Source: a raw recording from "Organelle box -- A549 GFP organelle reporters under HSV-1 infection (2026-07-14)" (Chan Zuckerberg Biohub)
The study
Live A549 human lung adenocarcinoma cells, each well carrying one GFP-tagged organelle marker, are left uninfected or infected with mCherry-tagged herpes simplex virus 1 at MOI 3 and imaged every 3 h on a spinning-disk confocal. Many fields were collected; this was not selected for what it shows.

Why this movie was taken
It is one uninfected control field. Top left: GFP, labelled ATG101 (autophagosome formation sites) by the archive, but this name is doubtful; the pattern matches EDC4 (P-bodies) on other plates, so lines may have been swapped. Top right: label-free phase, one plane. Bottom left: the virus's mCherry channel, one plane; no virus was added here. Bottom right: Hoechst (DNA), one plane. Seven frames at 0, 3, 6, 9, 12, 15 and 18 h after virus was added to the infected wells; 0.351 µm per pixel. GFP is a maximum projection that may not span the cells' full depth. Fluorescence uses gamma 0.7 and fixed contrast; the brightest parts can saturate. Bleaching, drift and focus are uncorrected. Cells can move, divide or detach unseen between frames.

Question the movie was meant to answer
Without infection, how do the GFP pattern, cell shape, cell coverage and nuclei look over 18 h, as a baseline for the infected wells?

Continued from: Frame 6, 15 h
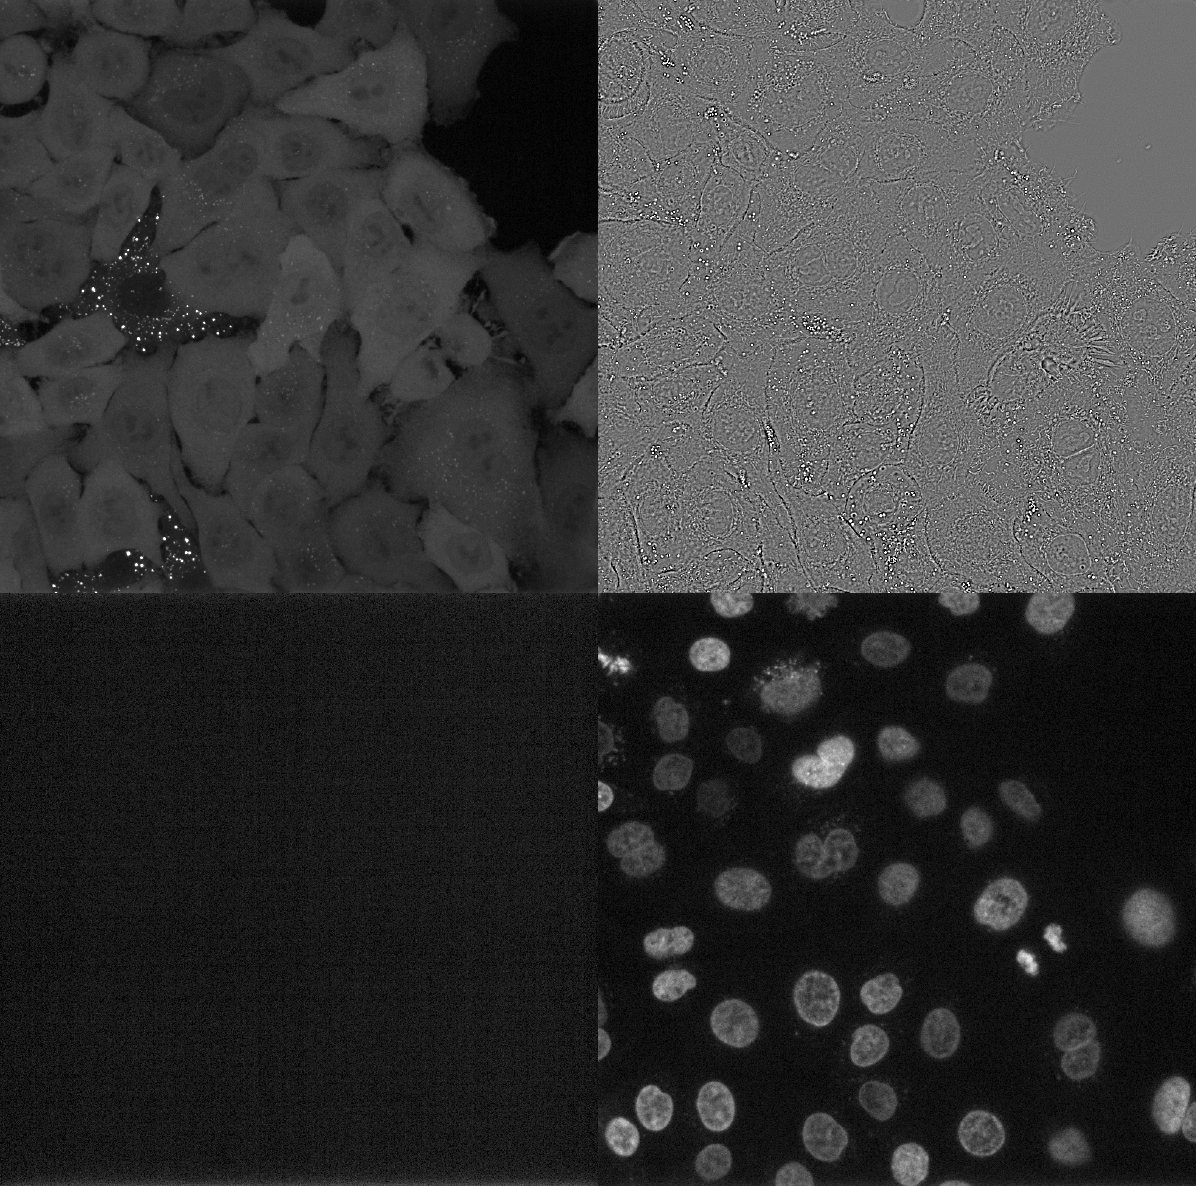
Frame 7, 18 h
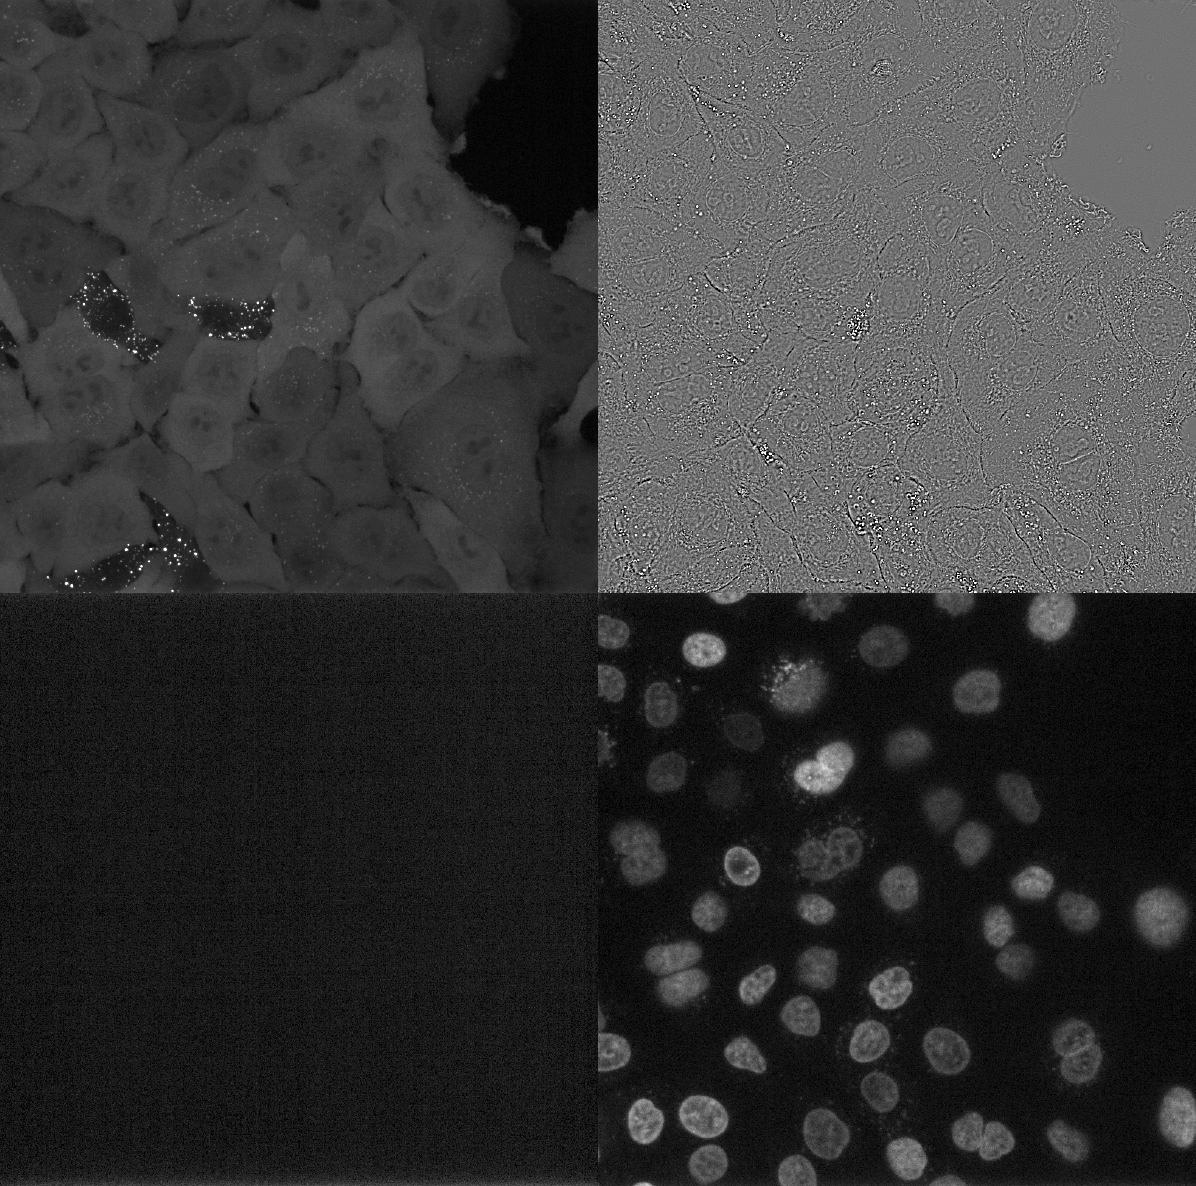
The uninfected sheet keeps proliferating, and a division now tests how the spot-rich state is inherited. The star-shaped spot-rich cell near the left edge has very probably divided: its large nucleus is replaced by two smaller ones in two compact cells, both full of bright condensates over a dim cytoplasm. A diffuse-GFP cell with a bright nucleus now lies between them; it probably moved in unseen. This is the second such case here and strengthens the link to lineage, perhaps through inherited cell state.

The telophase pair right of centre has completed division: chromatin has decondensed into two oval nuclei, and the spreading daughters have closed the gaps. Their neighbour, coarsely textured at 15 h and so possibly in prophase, has also produced two nuclei. The left-edge mitotic cell and at least two cells below the star-shaped cell have very probably divided, leaving mostly diffuse-GFP daughters.

Cytokinesis may not always finish. Near the bottom, a single round nucleus is replaced by two pressed together in what looks like one cell body. The daughters just below the star-shaped cell, separated by a gap at 15 h, now have flattened, apposed nuclei with no clear boundary. Binucleate cells may thus arise here without virus, though a thin seam could be missed.

Cells advance with ruffled edges into the upper-right space, though some remains open. Hoechst specks, apposed and lobed nuclei persist without virus; mCherry stays at background. GFP identity remains unresolved.

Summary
These A549 cells spread, crawled and divided throughout, turning a loose sheet into a nearly continuous layer without virus. Coverage rose from about 57% at 0 h to 93% at 18 h; the central opening narrowed by 6 h and sealed by 9 h, while part of the upper-right space stayed open. Visible nuclei rose from roughly 35 to more than 50, mostly through inferred divisions, although migration into the field may contribute. The clearest mitosis was the late anaphase or telophase pair at 15 h, which had become two spreading daughters by 18 h.

Most cells lost small GFP puncta between 0 and 3 h, about fourfold per area, and did not regain them: the slight rise at 9 h was minor and the density stayed low to 18 h. The haze also dimmed until 6 h and then brightened, in both cell types, so transfer from spots to the diffuse pool is not shown. A minority kept large, bright spots over dim cytoplasm, and two of these cells very probably divided (by 3 and 18 h) into spot-rich daughters. P-bodies dissolving after handling would fit the early loss, but the marker's identity is unproven. Cytokinesis may have failed in a few cells: at 15 and 18 h, newly divided nuclei lay pressed together with no visible boundary between them.

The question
This movie answers the question partly. It gives a clear baseline for shape, coverage and nuclei: cells flatten and fill gaps (0, 6 and 9 h), proliferate (15 and 18 h), and mostly keep oval nuclei with dark nucleoli. Lobed, apposed and speck-flanked nuclei occur without virus, so they cannot alone indicate infection. mCherry stays at background.

For GFP, the baseline is an early, lasting loss of small puncta plus rare, persistent spot-rich cells. The early loss is not peculiar to this field: three other uninfected fields, from this well and a second one, lose puncta between 0 and 3 h too, about 1.7- to 4-fold, and stay low. Loss of puncta by 3 h in infected wells therefore cannot be credited to virus without this comparison. Handling, bleaching and depth coverage may contribute, and 3 h gaps hide most mitoses.

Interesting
1. The spot-rich state passes through two probable divisions. These cells have a haze about 60% as bright as the others', so higher expression alone does not explain them; a distinct clone, cell state or cells from another tagged line could. A similar rare cell appears in a second field of this well, and a field of another well holds two cells with a wholly different, saturating GFP pattern, so mixed lines are plausible. I am fairly confident of the persistence, not the cause. Sorting and genotyping these cells, with EDC4 and ATG101 immunostaining, would test it.

2. One cell above the left spot-rich pair has a faint but sharply outlined nucleus from 0 to 6 h, and both probable daughters stay faint from 9 to 18 h. This weakens the earlier out-of-plane explanation for this cell. Its lineage may export Hoechst: A549 cultures contain a Hoechst-excluding side population, about 6% in one study, enriched in ABCG2 (PMC6000669). Confidence is moderate to low. Z-stacks, ABCG2 inhibition and a fixed-cell DNA stain would test it.

3. Hoechst specks persist beside one nucleus throughout; fainter ones lie near others from the start and flank more by 15 and 18 h. They could be dye-loaded lysosomes, mitochondrial DNA or mycoplasma. The specks are clear; their identity is unknown. LysoTracker, mitochondrial staining and mycoplasma PCR would separate these.

